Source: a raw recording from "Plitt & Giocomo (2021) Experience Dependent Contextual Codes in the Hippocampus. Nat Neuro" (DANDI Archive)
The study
Head-fixed mice run virtual linear tracks whose appearance is blended between two extremes (morph 0 and 1) while hippocampal CA1 is imaged by two-photon microscopy through an implanted cannula. Groups differ in which morphs they were trained on; the authors ask how prior experience shapes the coding of position and context.

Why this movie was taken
It is one of many sessions in the collection, and the excerpt was not chosen for its content. Awake male wild-type mouse R6, rare morph group (trained largely on the extremes). Neurons of the CA1 pyramidal layer express jGCaMP7f (AAV1-syn), brighter as calcium rises with firing. Left: fluorescence. Right: same field, rise above each pixel's clip median divided by local noise; bright spots are active cells, fine speckle is noise. 140 frames, about 0.32 s apart (5 raw frames averaged, then smoothed over neighbouring frames), 0 to 44.95 s; rigidly aligned, binned 2x2, fixed contrast; scale not recorded. Lap 75 (morph 0.75) 2.8-36.3 s; lap 76 (morph 0.5) from 38.1 s. Reward 19.0 s (318 cm); licking 18.9-20.4 s. Mean speed is about zero at 4-8 and 20-28 s, and low at 32-34 s. The track is not shown.

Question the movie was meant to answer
Which cells become active, when, and does activity vary with position, running, reward or lap?

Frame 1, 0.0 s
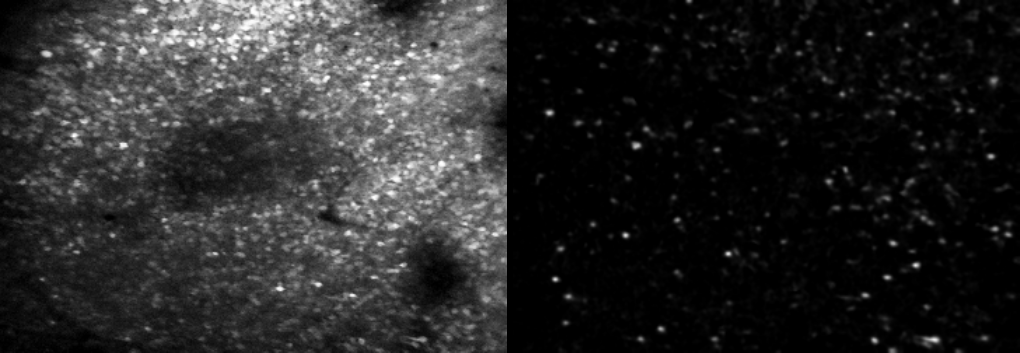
CA1 pyramidal cells, packed into a thin sheet, carry the hippocampal output that this experiment probes. Each cell receives input from CA3 and entorhinal cortex, and local inhibitory interneurons keep most of its neighbours quiet. In other work, many of these cells act as place cells, firing in bursts at one position and often changing their firing when the context changes. Each burst admits calcium, which jGCaMP7f reports as a brightening followed by a slower decay. In slices that decay takes only about a tenth of a second after a few spikes (PMC12045362), but in a living, heavily labelled cell it may last far longer, so a bright spot shows recent firing rather than spikes at that moment. The recording asks which cells join in as this mouse, trained mainly on the extreme morphs, crosses an intermediate track, stops and takes reward.

Lap 75 has not yet begun, and the network is already sparsely active: a few dozen compact, soma-sized spots stand above baseline among many hundreds of labelled cells. The active cells are scattered between silent neighbours, as expected where nearby CA1 cells have largely unrelated place fields. Thin curved streaks among the cells to the right may be processes or residual tissue movement, so I trust only the round spots. The dark patches are probably vessels, or places where the curved layer leaves the focal plane, rather than silenced cells. One frame cannot link any cell to position.

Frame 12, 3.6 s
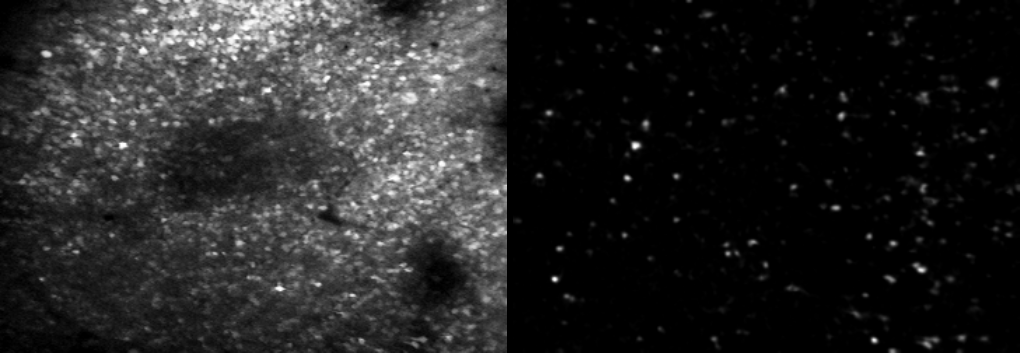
The active set is turning over: some cells fade while others start firing, and most labelled neighbours stay quiet. Many of the weakly active cells toward the upper right fade within the first two seconds. Over the same period other cells rise, including one of a close pair on the right that appears at about 1.3 s and is still strengthening at 3.6 s. A bright cell left of the central dark patch stays on throughout. That need not mean continued firing, because calcium signals clear slowly here: after three seconds even the faster-fading bright cells keep about half of their signal. Rises date firing better than brightness does.

Much of this exchange precedes the start of lap 75 at 2.8 s, and no synchronous recruitment follows it, so the lap start alone cannot explain it. The mouse is slowing from a fast run between laps to the stop at the track's start, so a change in behavioural state is a strong candidate; cells tuned to successive positions remain possible, and one pass cannot tell these apart. The curved streaks fade along with the weak background, which fits residual movement settling but does not exclude active processes.

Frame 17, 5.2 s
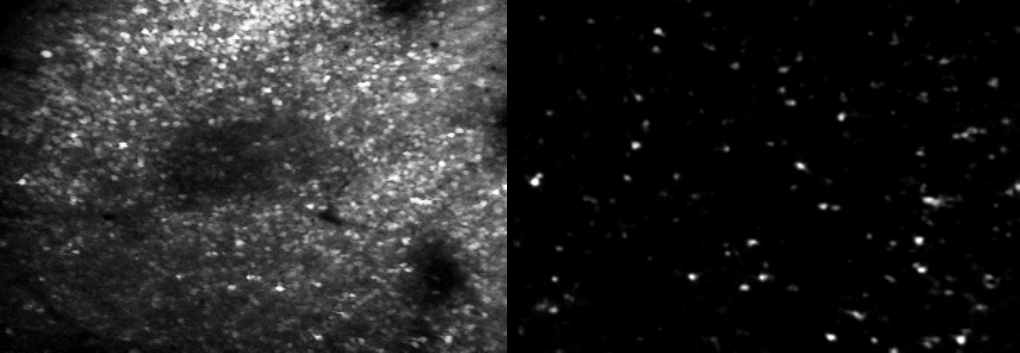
The network stays active as the mouse comes to rest near the start of the track: a new set of CA1 cells starts firing while part of the earlier set fades. Just above the close pair on the right, one cell climbs from weak at 3.6 s to near its maximum by 4.5 s, then holds. A cell at the far left edge rises from about 3.9 s, and several near the lower edge join by 4.2-4.5 s. Meanwhile a bright cell at the lower left dims steadily.

The clearest newcomers begin within about half a second of one another, just as running stops at about 5 cm. That is too close for a walk through successive place fields and suggests a shared trigger, though the number starting together is not beyond what independent timing could give. Cells tuned to this stopping place or to immobility could explain them, as could reactivation during sharp-wave ripples, known from other work at rest but not resolvable here. Once risen they hold, which slow indicator decay alone could produce.

On the right, an elongated signal grows while nearby somata stay sharp, so it is probably an active cell with a process rather than movement.

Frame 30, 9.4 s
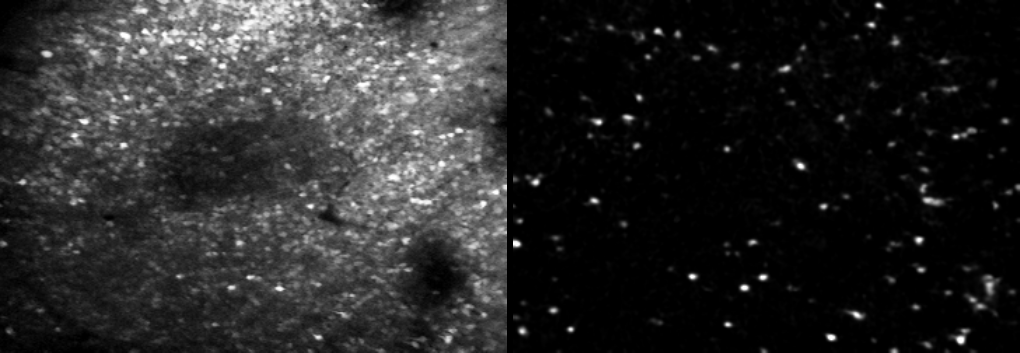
CA1 keeps adding active cells while the mouse stands still at about 5 cm, so the turnover cannot simply reflect progress through successive place fields. Between about 5.8 and 7.1 s one cell switches on low at the left edge and another below the left-hand cluster. Two neighbours farther up are moderate at 7.1 s and strong by 8.1-8.4 s. Meanwhile a bright cell left of the central dark patch and one of the close pair on the right slowly dim.

A trio below the centre and a cell at the lower edge stay bright throughout, even as the standstill ends near 8 s. Fading cells here lose their signal only over several seconds, so this persistence may be lingering calcium rather than repeated firing. The staggered newcomers are better evidence of fresh activity: a code for the current place, immobility, reactivation, small movements or a changing internal state could each recruit them.

After 8 s no group switches together. The faint speckle spreading at 9.4 s, as the mouse runs, may be tissue motion, but the irregular right-hand patch has grown in place since the stop and is probably clustered active cells and processes.

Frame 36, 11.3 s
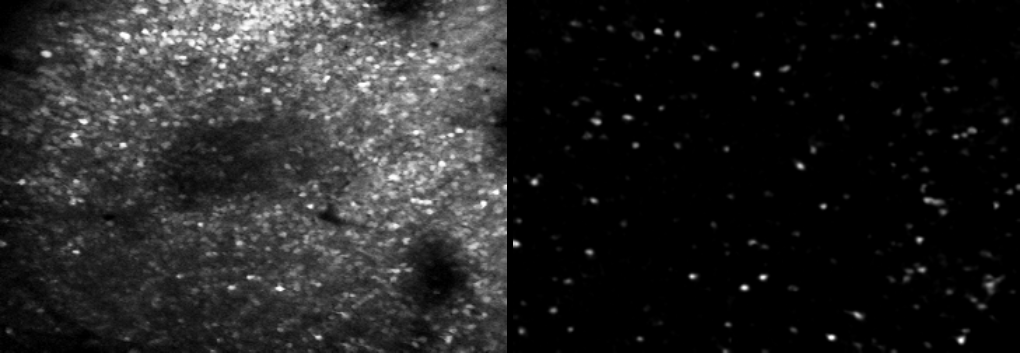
CA1 activity is handing over gradually after the first dash of the lap: most cells active during the stop are weakening while a few new ones start firing. The mouse has run from about 5 to 67 cm and now slows to roughly 10 cm/s. The dimming is spread across the field and takes about two seconds, no slower than these cells normally lose their calcium signal, so their firing may have stopped outright when running began. The trio below the centre is weaker but still on three seconds after the standstill ended; with such slow clearance this does not decide between an immobility code, a broad place field and a slow change of state.

Against this decline, a cell near the top centre appears by about 10.7 s and is among the brightest by 11.3 s. One at the lower left and several weak cells on the right also rise, including a pair beside the lower-right dark patch from about 10.7 s. These staggered onsets could be place cells being recruited as the mouse advances, but one pass cannot show it. They also argue that a focal shift is not the whole explanation.

The background speckle subsides, and the diffuse right-hand patch keeps its shape as it fades, as slowly clearing calcium in cells and processes would.

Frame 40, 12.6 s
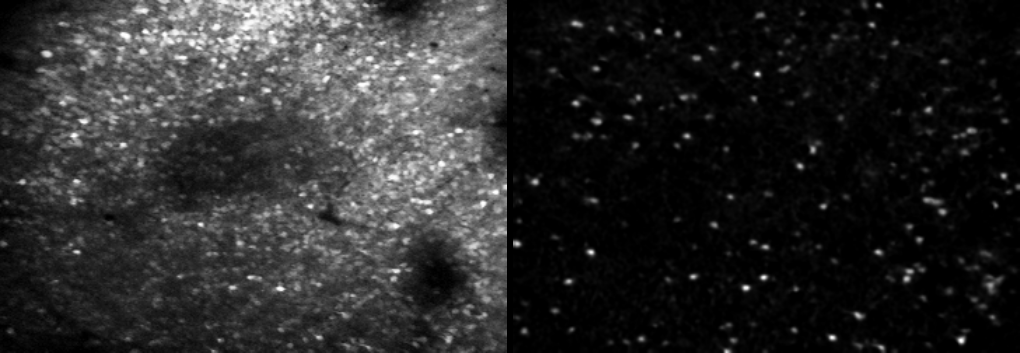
CA1 moves from the fading of the last note to fresh recruitment as the mouse speeds up again: many cells start firing while the old ones only slowly dim. Several in the upper left, nearly silent at 11.3 s, are clear by about 12.0 s and strong by 12.6 s. One left of the lower-right dark patch also rises, while one in the lower left and the pair beside the dark patch strengthen. Among the older set, the cell right of the central dark patch dims, and the trio below the centre persists, as slowly clearing calcium would.

The onsets are scattered among silent neighbours but bunched in time: some twenty cells rise most steeply near 11.6 s, more than independent timing would give. The mouse is then at about 85 cm and moving from a slow stretch into a run averaging 54 cm/s, so a shared rise in drive with speed or arousal is likely, and place fields near this position could select which cells respond. Reward is still over six seconds away, so it cannot be the trigger.

From 12.3 s faint speckle spreads across the field, probably slight tissue motion rather than widespread firing; I trust only the compact spots that rose before it.

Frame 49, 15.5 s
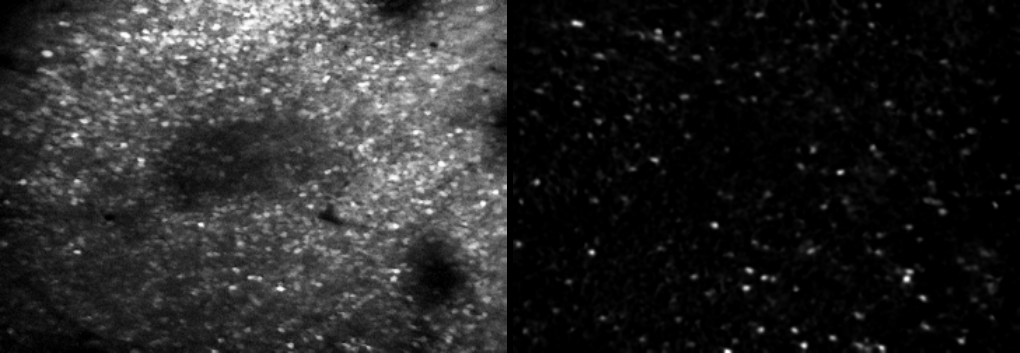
CA1 recruitment slows as the run continues: most cells recruited earlier now fade, with a smaller set starting to fire. Several upper-left cells that rose around 12 s are clearly weaker by 14.2 s, and a bright cell near the lower-right corner fades from about 12.9 s. Brief activity of this kind is what place cells would show as the animal passes through their fields, although a change in speed or arousal could also end it. Active cells keep about two thirds of their signal after three seconds, so the broad decline may be calcium clearing after firing has stopped. The trio below the centre weakens in the same way.

Against this fall, a cell on the right, near silent at 14.2 s, appears at 14.6 s and is strong by 15.5 s; two neighbours above it follow more weakly. Several cells near the lower edge also strengthen, and a pair beside the lower-right dark patch stays bright. These separate onsets, spread over some three seconds in which the mouse covers well over 100 cm, fit successive place fields and argue against a purely optical dimming. Reward is still 3.5 s away, so reward delivery cannot drive them, though approach to its location could.

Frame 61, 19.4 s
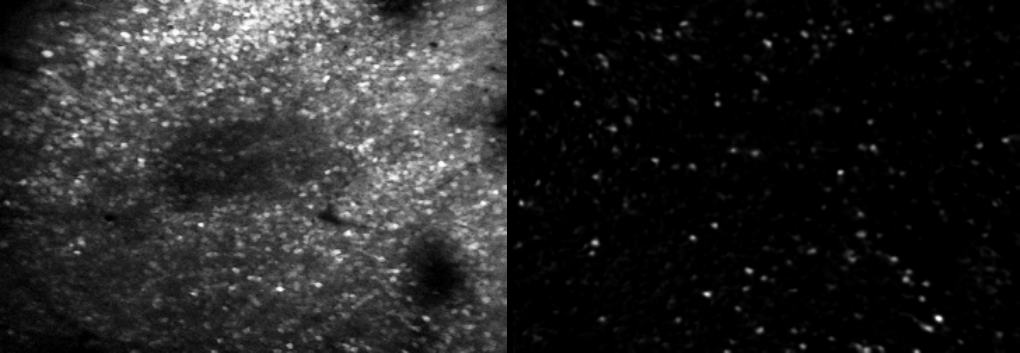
CA1 hands over to a new set of active cells as the mouse nears reward, and the handover starts before reward arrives. The pair beside the lower-right dark patch stays strong until about 16.8 s, then fades over some two seconds. The cell on the right that appeared at 14.6 s stays bright until about 18 s, then weakens. Meanwhile one cell low in the centre switches on between 17.5 and 18.1 s, and several in the upper left strengthen by 18.8 s.

The clearest newcomer, near the lower-right corner, is faint at 17.5 s and climbs to be among the brightest at 19.4 s. Its rise begins over a second before reward at 19.0 s and licking at 18.9 s, so neither can have started it, though either could add to the later increase. A place field near the reward site, anticipation or slowing would all fit. A thin curved streak joins it at 19.4 s, possibly its own process filling with calcium.

No field-wide burst accompanies reward so far.

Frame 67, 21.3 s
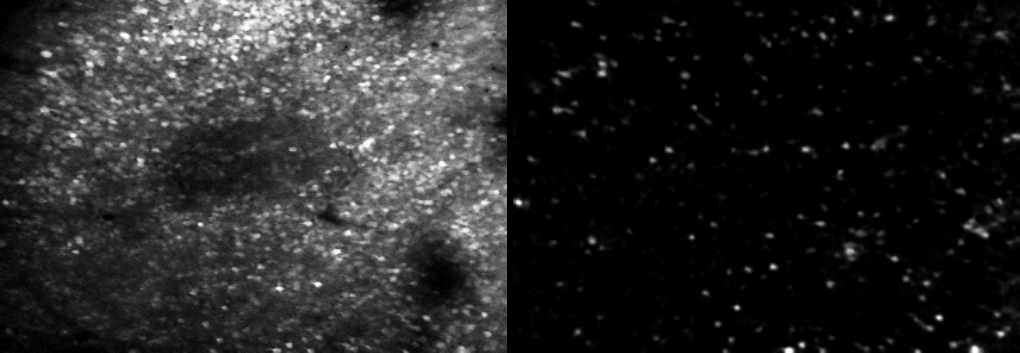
CA1 moves from its reward-approach set to a new set as the mouse stands at about 321 cm and finishes licking. The lower-right corner cell stays bright through most of the licking, then slowly weakens. Low in the centre, one cell fades by 19.7-20.0 s while another nearby switches on at 20.0 s. A cell at the far left edge rises from about 20.0 s, and irregular patches larger than single somata grow on the right.

Recruitment then gathers pace rather than tailing off: at 21.0-21.3 s a cluster in the upper left, cells near the centre and others at the lower edge rise almost together. Some thirty cells rise most steeply in a single third of a second, about twice what independent timing would give. This follows reward by about two seconds and the last lick by under one, so a delayed reward signal, the end of licking or a shift into quiet immobility could trigger it; grouped firing in ripples is another candidate, not resolvable here. The tissue also sharpens slightly as licking ends, but labelled cells in general gain only a few per cent of contrast, too little to produce these rises.

The left-edge cell is not the one that rose during the first stop, so it gives no support to a general immobility signal. The right-hand patches are probably clustered cells and processes, though a small focal shift could contribute.

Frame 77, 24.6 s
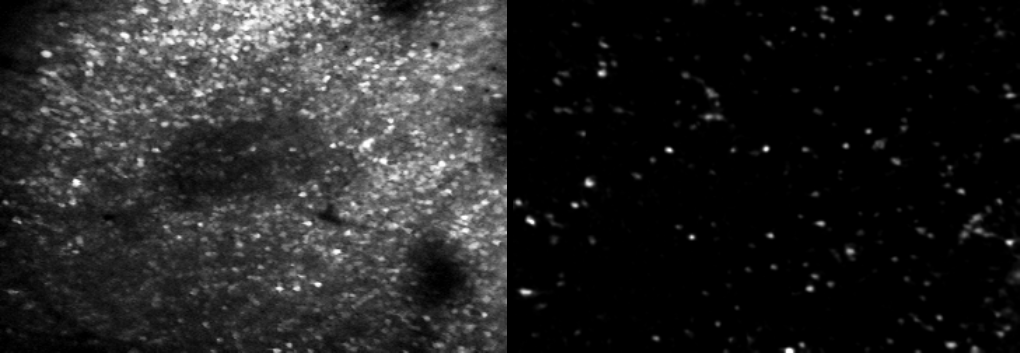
CA1 keeps rotating its active cells more than two seconds after licking ended, while the mouse stands still at 321 cm, so neither movement along the track nor reward consumption is needed to drive the exchange. Overall activity thins as fewer cells join: the upper-left pair peaks around 22-23 s and then weakens, the far-left-edge cell fades, and the bright lower-right cells dim. Against this, a cell below the left-hand cluster appears by 23.0 s, as do two near and low at the left edge, and another beside them follows late. All strengthen to 24.6 s.

These are not the cells that came on in similar places during the first stop: the earlier ones stay silent now, and the present ones were silent then. A general immobility signal carried by the same cells is therefore unlikely here. Cells tied to this stopping place fit better, and in other head-fixed mice CA1 place cells go on encoding location during immobility (PMC13400744); ripple-linked reactivation and elapsed time at rest remain possible. One lower-edge cell stays bright throughout, which slow calcium clearance could explain.

A branched, elongated signal left of centre at 24.6 s is probably processes, as the tissue is steady.

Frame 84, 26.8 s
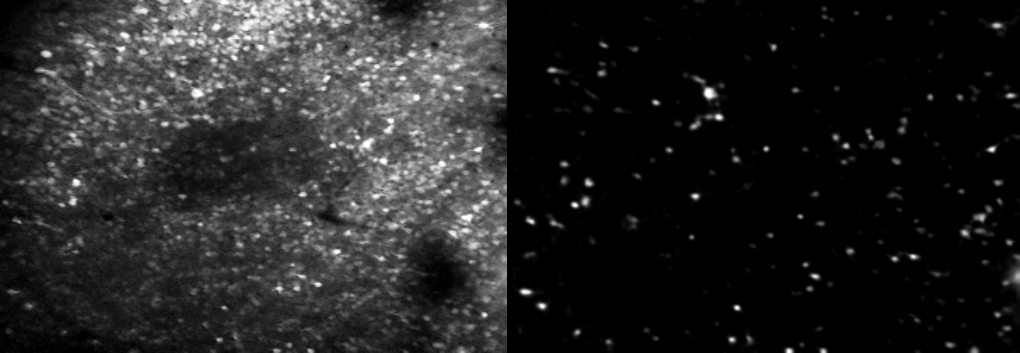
CA1 moves from the thinning of the last note to renewed recruitment while the mouse is still at rest, so neither track progress nor reward consumption is needed to drive it. The branched signal left of centre proves to be an active neuron: its soma brightens steadily from 24.9 s to become among the brightest by 26.2 s, and its attached processes brighten too. Neighbouring somata stay sharp, so motion is unlikely. Pyramidal dendrites mostly run across the layer rather than along it, and the syn promoter also works in interneurons, so this may be an interneuron, though shape alone cannot identify it. Its rise over more than a second suggests a train of firing rather than one burst.

From about 26.2 s, one cell below the central dark patch, another low in the centre and a second low at the left edge come on, with several near the left-hand cluster and a group on the right. Many of these begin within about half a second, while two bright cells left of centre fade. The bunching fits ripple-linked reactivation or a shift of internal state better than cells recruited independently; small body movements also remain possible. The right-hand newcomers at 26.5-26.8 s, some angular in outline, hold their shape in steady tissue and are probably active cells. A large blurred glow at the right edge is probably a source outside the focal plane.

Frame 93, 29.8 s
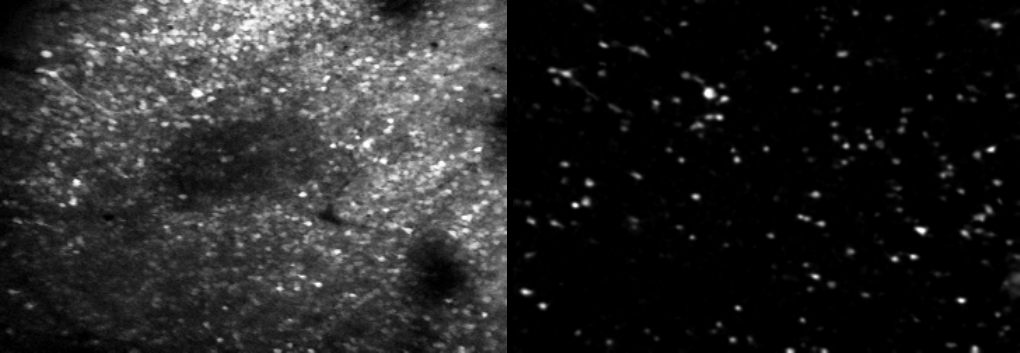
CA1 makes a gradual transition out of rest: cells active late in the stop weaken while others join, with no common switch when the standstill ends near 28 s. The two cells low at the left edge stay bright to about 28.5 s and then dim, as does one low in the centre. That decline fits firing tied to this stop, although slow calcium clearance blurs its timing. The branched neuron's soma remains bright, nearly five seconds after its rise, while its processes weaken by 29.8 s. Because somatic signals here take several seconds to halve, this does not show that it fires beyond the stop.

Among the newcomers, one cell just above the lower-right dark patch starts to climb by about 27.2 s, before running resumes, and keeps strengthening to 29.1 s. A small cell beside the branched neuron also rises from about 27.2 s. Another strengthens right of the central dark patch, and a third is clear near the lower-right corner by 28.8 s. The mouse has advanced only a few centimetres by 30 s, so successive place fields explain little of this; movement onset, preparation for it or arousal fit better. In the upper left, a long thin process lights up from an active soma by 27.8 s, also before running, so running probably did not start it.

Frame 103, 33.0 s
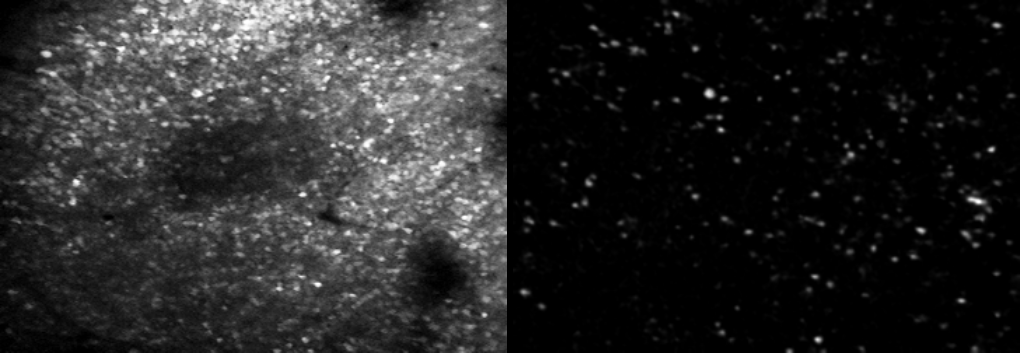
CA1 moves from the post-rest recruitment into a gradual decline, which starts while the mouse runs from about 327 to 398 cm and continues as it slows to a third stop. The cell above the lower-right dark patch peaks around 29-30 s and fades slowly over the next three seconds, as do the lower-right corner cell and the pair low at the left edge. A place field being left behind would give the rise and fall of the first cell, though so would a response tied to the start of movement. The branched neuron's soma weakens only slowly and is still bright eight seconds after its rise, but its fading is no slower than that of cells around it, so firing may already have ended. The thin upper-left process fades too.

Against this fall, an elongated structure near the right edge emerges around 31.7-32.3 s and is among the brightest by 33.0 s. Neighbouring somata keep their shape, so it is probably a neuron with a process or adjoining active cells, not motion. One cell right of the central dark patch and one at the lower edge also strengthen, most of them as the mouse comes to rest near 398 cm. Slowing or this new position could recruit them; reward, 12 s earlier, is an unlikely direct trigger.

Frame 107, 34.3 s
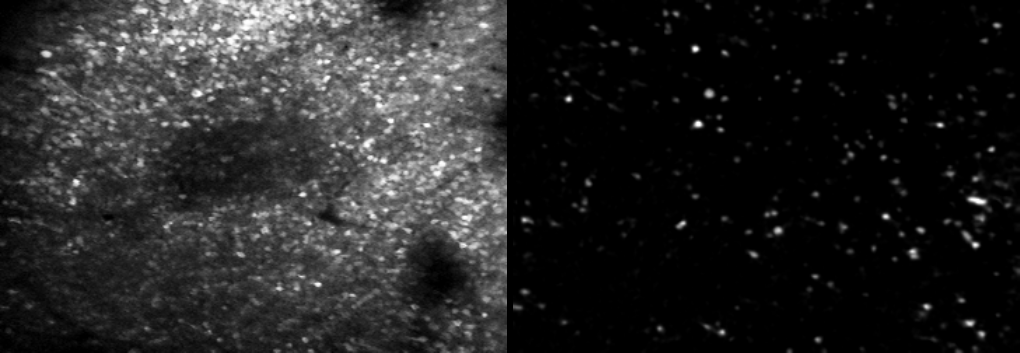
CA1 reverses the decline of the last note while the mouse stands almost still near 398 cm: scattered new cells start firing while the previous set keeps fading. Above the central dark patch, one cell goes on strengthening, and another just below the branched neuron's soma follows from about 33.3 s; both are among the brightest by 34.3 s. On the right, one cell climbs steadily from 33.3 s, two touching cells near it brighten together, and another below the lower-right dark patch joins only at 34.0 s. Meanwhile the lower-edge cell and the pair low at the left edge dim.

Most onsets fall at 33.3-34.0 s, before or just as the mouse sets off again, and track position has not changed for over a second. Cells strung along the end of the track therefore cannot explain the sequence. Cells tuned to this one place, preparation to move, arousal or reactivation at rest could, and one stop cannot separate them.

The elongated structure at the right stays bright and fixed in shape, so it is an active cell or cells rather than motion. Faint streaks nearby at 34.3 s may be slight tissue movement.

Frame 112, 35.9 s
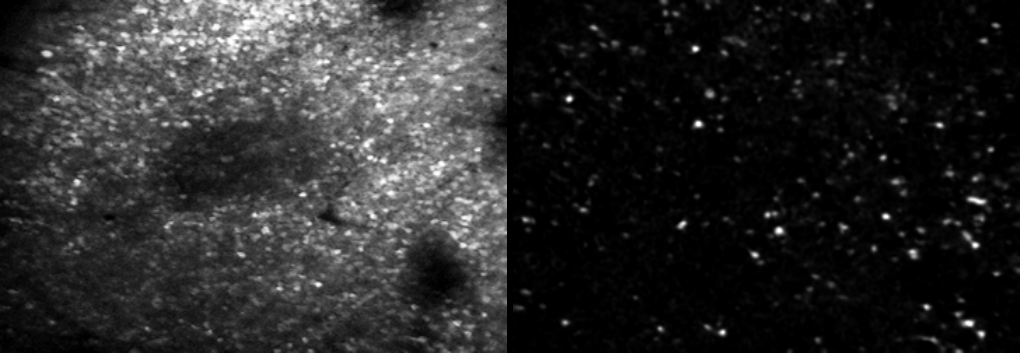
CA1 largely holds its late-lap active set as the mouse accelerates from its stop near 399 cm to the end of lap 75, in contrast to the quick recruitment of the last note. The cell above the central dark patch and the one just below the branched neuron's soma stay bright, as do the cells in the lower-right corner. Signals here take several seconds to halve, so a steady spot over this short interval shows that these cells fired recently, not that they are still firing. The branched neuron's soma is clearly dimmer by 35.6-35.9 s, some eleven seconds after its rise, at the pace expected of clearing calcium.

Few cells join: one right of the central dark patch and a neighbour below it strengthen gradually, while several on the right and at the left edge weaken. Little recruitment as speed rises to tens of centimetres per second suggests that running alone does not switch on a large new set; broad fields at the end of the track could also hold the present one, and one pass cannot separate these.

Faint speckle spreads from 35.6 s, with a curved streak at the lower edge by 35.9 s; slight tissue motion is likelier than widespread firing before the lap change.

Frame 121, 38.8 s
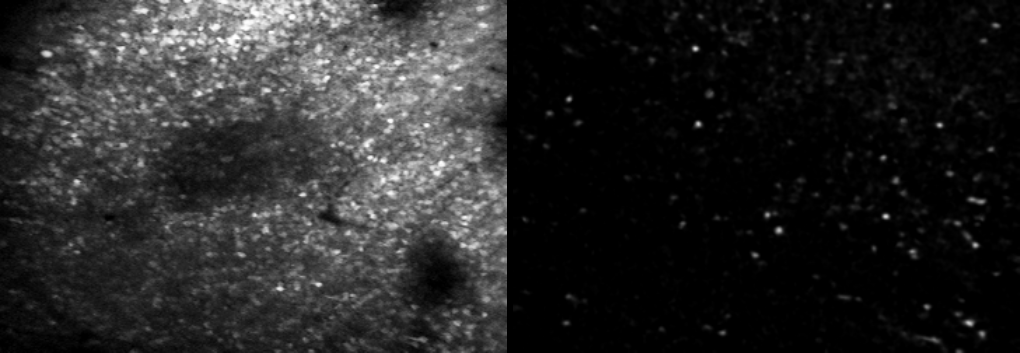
CA1 recruitment nearly stalls across the gap between laps: late-lap cells dim over about three seconds and no strong new set replaces them, even 0.7 s after lap 76 begins. The cell just below the branched neuron's earlier position, the lower-edge cell and the elongated structure at the right all weaken without changing shape, while a cell above the lower-right dark patch remains among the brightest. A few faint spots appear in the upper left, too weak to call recruitment.

The fade itself is ordinary: active cells keep about two thirds of their signal over this interval, as they do in other stretches of the movie, so calcium clearing after firing stops could account for it. What changes is that almost nothing new starts, although the mouse runs at about 73 cm/s through the gap. Running alone therefore does not recruit a large set here, and the loss of track cues that normally drive place cells is a reasonable, untested explanation. The falling background follows the end of the speckle that spread during fast running. The tissue stays aligned and labelled cells lose only about two per cent of contrast, so a focal shift adds little, though the lengthening streak at the lower edge leaves some local movement possible.

